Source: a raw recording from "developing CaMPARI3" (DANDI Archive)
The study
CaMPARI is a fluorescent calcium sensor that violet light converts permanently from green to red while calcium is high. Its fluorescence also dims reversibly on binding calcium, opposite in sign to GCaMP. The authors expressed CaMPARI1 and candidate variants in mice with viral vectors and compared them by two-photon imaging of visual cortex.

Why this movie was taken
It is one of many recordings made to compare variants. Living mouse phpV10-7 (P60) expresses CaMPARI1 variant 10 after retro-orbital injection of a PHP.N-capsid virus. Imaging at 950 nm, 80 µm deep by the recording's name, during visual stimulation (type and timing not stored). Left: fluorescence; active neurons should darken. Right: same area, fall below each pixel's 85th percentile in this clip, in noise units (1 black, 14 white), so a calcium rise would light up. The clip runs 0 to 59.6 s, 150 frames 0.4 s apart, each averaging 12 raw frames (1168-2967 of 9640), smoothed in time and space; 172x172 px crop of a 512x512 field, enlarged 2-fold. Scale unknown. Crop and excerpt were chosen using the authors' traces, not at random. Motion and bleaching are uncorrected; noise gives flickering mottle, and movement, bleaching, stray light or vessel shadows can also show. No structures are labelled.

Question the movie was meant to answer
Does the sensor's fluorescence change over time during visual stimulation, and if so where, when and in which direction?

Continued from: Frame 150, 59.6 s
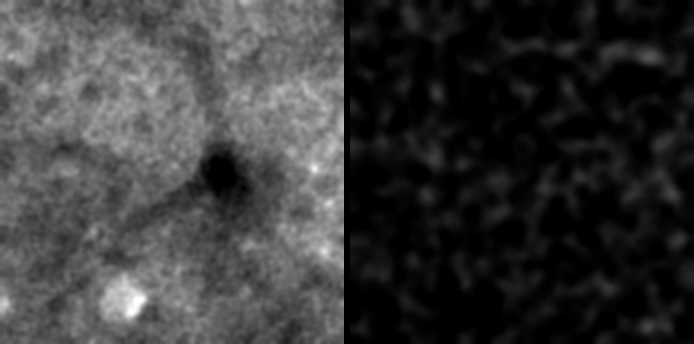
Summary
Neurons in this mouse's upper cortex carry a CaMPARI1 variant. When firing opens voltage-gated channels, calcium should bind the sensor and dim it, and clearance should restore its fluorescence. Diffuse neuropil, a presumed vessel and one bright probable soma dominate the field, with several fainter ring-like somata present throughout.

The bright soma was about 5% dim in the first two seconds, recovered by about 3 s, then dimmed in three main episodes. The first, about 16 to 20.4 s, reached 8%. The second began around 21.2 s, reached 17% at 24.0 s, was half gone 1.6 s later and mostly over by 27 s. The third grew from about 28 s, reached 11 to 12% between 32 and 35 s and ended by 36.8 s. Calcium rises from spiking probably explain most of the second and third. Later dips, near 7% at 40.8 s and 8% at 56.8 s, are ambiguous.

The neuropil dimmed with the soma, evenly across the field: about 3% in the first episode, 4% in the second and 3% in the third. It also dimmed by about 4% at 55 to 57 s, when the soma added little of its own. This could be diffuse calcium in dendrites and axons or a change in overall brightness. The vessel showed no sustained dilation.

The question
The movie answers this partly. Fluorescence does change: one soma dims and recovers, the direction expected for calcium binding. The 23.2 to 26.0 s frames show it best: the dimming fills the cell body, exceeds that of the neuropil by more than 13% at 24.0 s and fades in place. Frames from 31 to 36 s give good but weaker support, about 7 to 9% beyond the neuropil, and 16 to 20.4 s weaker still, about 6%. The soma also drifts by about 4% either way at other times. Its return to or above its upper level at 43 to 47 s argues against bleaching. Sideways movement is negligible; slight plane changes, clearest near 40 s, cannot explain the main episodes easily but remain possible. Without stimulus timing, no episode can be called visual, and a crop chosen using the traces cannot show how common such responses are.

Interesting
1. The whole field dims by up to 4% in step with the soma. Shared input or arousal could raise calcium in neuropil and soma together, or brightness could waver and add to every structure's fall. Similar field-wide fluctuations accompany bright structures in other recordings of this dataset. Confidence in the shared dimming is high, in its cause low. A co-expressed calcium-insensitive marker, with stimulus and running records, would test it.

2. The second episode is brief and deep, the third shallower and about eight seconds long. A burst followed by sustained lower-rate firing could produce this. Confidence is moderate that the time courses differ, low about the cause, since the sensor's own release of calcium takes seconds in purified CaMPARI1 (PMC6202339). Cell-attached recording during unsmoothed imaging would relate spikes to dimming and recovery.

3. Only the brightest soma responds clearly, while the fainter rings stay close to the neuropil. This could mean sparse firing, or that dimming is easier to detect in a brightly expressing cell. Confidence is low, because the rings are faint. Volumetric imaging with a calcium-insensitive marker would separate expression from activity.

